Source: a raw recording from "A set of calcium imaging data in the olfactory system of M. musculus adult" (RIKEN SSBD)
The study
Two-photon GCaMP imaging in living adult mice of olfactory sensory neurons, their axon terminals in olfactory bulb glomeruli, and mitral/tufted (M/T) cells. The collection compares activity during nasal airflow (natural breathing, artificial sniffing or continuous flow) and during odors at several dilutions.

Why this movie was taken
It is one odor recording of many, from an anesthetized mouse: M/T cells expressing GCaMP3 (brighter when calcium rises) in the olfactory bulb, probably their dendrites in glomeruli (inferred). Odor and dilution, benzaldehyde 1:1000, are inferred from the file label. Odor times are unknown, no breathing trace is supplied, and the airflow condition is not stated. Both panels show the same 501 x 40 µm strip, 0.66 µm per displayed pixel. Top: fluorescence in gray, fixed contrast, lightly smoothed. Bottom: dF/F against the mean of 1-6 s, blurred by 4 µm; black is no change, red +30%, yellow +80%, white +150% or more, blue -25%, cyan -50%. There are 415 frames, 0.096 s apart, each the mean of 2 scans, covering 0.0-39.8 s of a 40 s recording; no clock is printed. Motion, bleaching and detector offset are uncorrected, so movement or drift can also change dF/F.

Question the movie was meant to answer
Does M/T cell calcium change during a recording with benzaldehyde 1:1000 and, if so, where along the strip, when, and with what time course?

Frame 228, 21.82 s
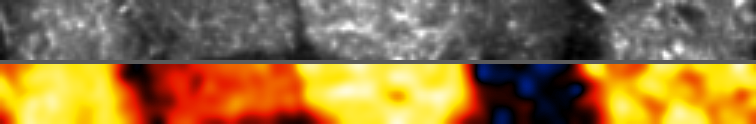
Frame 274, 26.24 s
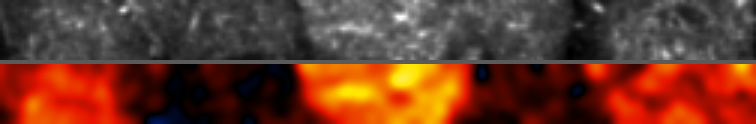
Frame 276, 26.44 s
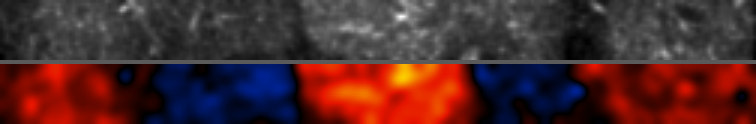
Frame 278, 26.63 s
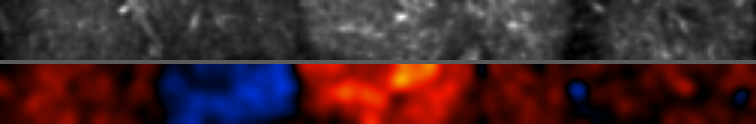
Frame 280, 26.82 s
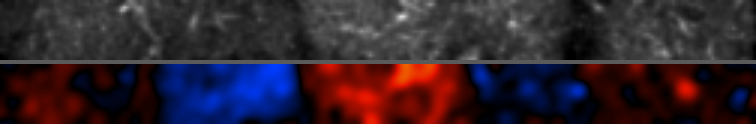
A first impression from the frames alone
The response changes to an every-second-pulse rhythm, and the end territory peaks out of phase with the others. Measured in the notes: from 22.40 to 24.71 s the block and far tissue favor every second pulse, 0.77 s apart instead of 0.38 s. The end territory peaks at 22.69, 23.46, 24.23 and 25.00 s, about 0.29 s after each strong beat and about 0.1 s before the expected weak one. It often swung over two cycles earlier in the response. The sheets agree in part: at 22.69 s the end territory is near its maximum while the block is low. Inference: M/T output may have entered a period-two regime, in which inhibition or synaptic depression outlasts one breath. Alternatively, breaths may alternate in depth and the end territory may answer the strong ones with a 0.3 s latency. The background explains neither. Four samples per cycle make simple aliasing of the 2.6 Hz rhythm unlikely.

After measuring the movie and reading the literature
Smell response briefly favors every second pulse
In one odor recording from one mouse, two of five measured patches of the olfactory bulb pulsed strongly on every second beat for nine beats, while a third peaked about 0.3 s after each of four strong beats; whether breathing or the brain circuit caused this was not tested.

The tests that would decide the cause, a breathing or flow trace, fixed artificial sniffing and a repeat trial, cannot be run on this single movie. What follows is one episode in one animal.

The strip holds several territories, probably glomeruli, that answer an odor-like event from about 16.3 s for ten seconds. A rhythm of about 2.6 Hz, likely breathing or imposed airflow, rides on it. From 21.98 to 25.08 s, block B and far tissue F alternate strong-weak in 9 of 9 beats, by +-65% of pulse size. B and F are near copies, so this counts once. Shuffling beats gives p=0.007 in F and 0.004 in B, but only 11 and 12 of 18 analysis settings stay below 0.05, and the window was chosen by eye. Equal pulses, two-scan averaged like the movie, do not produce the pattern.

The end territory L peaks 0.29 s after 4 of 4 strong beats. Its own alternation is fragile (4 of 18 settings). It runs a quarter of the doubled cycle late, not in antiphase. Nor is the rhythm a new late state: B and F alternated at 17.2-18.75 s, stopped, and resumed.

My reading, inferred and about 55% likely, is a shared drive that alternated for a few cycles, read out with territory-specific latency. L and M also start 0.4-0.6 s late and end about 0.2 s late. A filter from F predicts M across the two periods in both directions. Against it, the filter predicts L above chance in only one of two directions, and L's lag is not fixed across episodes. A bulb-generated period-two state is about 25%.

The proposed control does not decide. The low-response territory C alternates by only +-12%, yet 9 of 18 settings reach p<0.05, and its late rhythm is little above its pre-odor fluctuations. Alternation of +-40% injected into C was found in only 3 of 16 placements, so its silence would mean little. Tissue motion is mostly single-beat, with weak two-beat components in some windows, and is only about 0.1 um.

The record does not mention alternation, and the source paper was not found. The nearest paper opened, PMC8059884, reports glomerulus-specific latency and nonlinear change over successive inhalations; PMC6397952 reports dependence on the previous sniff. What remains unmatched in searches is the strong-weak alternation itself, in two territories for nine beats, with cause untested.

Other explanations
1. Period-two state generated in the bulb (inhibition or depression outlasting one breath), about 25%.
For: F and B alternate by +-65%, C only by +-12%; B before odor does not alternate (p=0.70); motion is mostly single-beat.
Against: nothing shows that breaths were equal; C may alternate too (9 of 18 settings); B and F alternate alike; the state comes and goes.

2. Two local mechanisms, about 12%: L is slow and often swings over two beats on its own (peaks at 18.20, 18.98, 20.15, 20.98 s).
For: the F-to-L filter predicts weakly.
Against: late subharmonic coherence between L and F is 0.99, although for a few cycles of a band-passed signal this is easily high.

3. Chance run of uneven beats, about 7%: window chosen by eye, significance depends on settings (11 of 18 in F).

4. Sampling, averaging, motion or bleed, about 1%. Simulated two-scan averaging gives a ratio of at most 0.18 (99th percentile); phase steps at territory edges; the dark gap has 0.0036 at 1.29 Hz against about 0.04 in F. Heartbeat aliasing was not tested.

Power of the internal control: alternation injected into C's own beats was found in 3 of 8 placements before odor and 0 of 8 after it at +-40%, and 3 of 8 and 8 of 8 at +-60%. C's lack of clear alternation is therefore not evidence of equal breaths.

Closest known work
Nearest opened: PMC8059884 (passages). Glutamate onto mitral/tufted dendrites during 2 Hz inhalation varies between glomeruli in latency and changes nonlinearly (facilitating, adapting, suppressive) over successive inhalations. Same: glomerulus-specific timing and inhalation-to-inhalation change. What is left as new: a strong-weak alternation over nine beats in two territories with a third delayed; not seen in the passages read.

PMC6397952 (passages): mitral/tufted responses can depend on concentration at the previous sniff. Same: one-sniff memory. Differs: imposed concentration steps.

PMC6597857 (passages): diverse mitral/tufted latencies and durations to single inhalations. Differs: 0.25 Hz, no alternation.

PMC6397951 (passages): onset latency set by glomerulus in juxtaglomerular cells, spread about 150 ms. Differs: other cells, smaller spread.

PMC7378796 (passages): respiration-locked signals, mean sniff interval 0.41 s under anesthesia (0.386 s here). Differs: inhalation averages would hide alternation.

PMC3610170 (passages): supposes sniffing affects responding and non-responding glomeruli equally, the logic of using C as control.

PMC6306510 (abstract only): rapid sniffing mimics a concentration increase.

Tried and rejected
- Sampling and two-scan averaging: equal pulses with 18 ms jitter gave 0.05 (99th percentile 0.18), against 0.61-2.43 observed. The display's fixed gray scale clips at most 1.3% of pixels late. Unaveraged scans are not supplied.
- Excerpting: this is one strip of one trial; the episode was selected after viewing.
- Motion: first script failed; the repeat recovered a known 2,3 px shift as 1.85,2.95 and found about 0.15-0.3 px motion. At 22-25.5 s B x motion has 0.164 px at 1.29 Hz (floor 0.109) and L x 0.109 (floor 0.045), so a small two-beat motion is not excluded. Motion correlates with C's trace (0.41-0.58), so C's pulses could include movement.
- C as breathing control: inconclusive. Its 1.29 Hz amplitude is 0.068 late and up to 0.056 before odor; power test failed at +-40%.
- Simple bleed into C: amplitude nearly uniform over its width (0.010-0.013), so not clearly bleed.
- One fixed filter for all territories: holds for M, only partly for L.
- Alternating beat intervals: not clear in F, but C (0.32-0.43 s) and M intervals do alternate somewhat at 22-25 s, which favors uneven breaths or uneven pulse shapes.
- L's significance: p=0.05 at first settings, but only 4 of 18 settings below 0.05.
- Not tested: heartbeat aliasing, repeat trials, breathing.

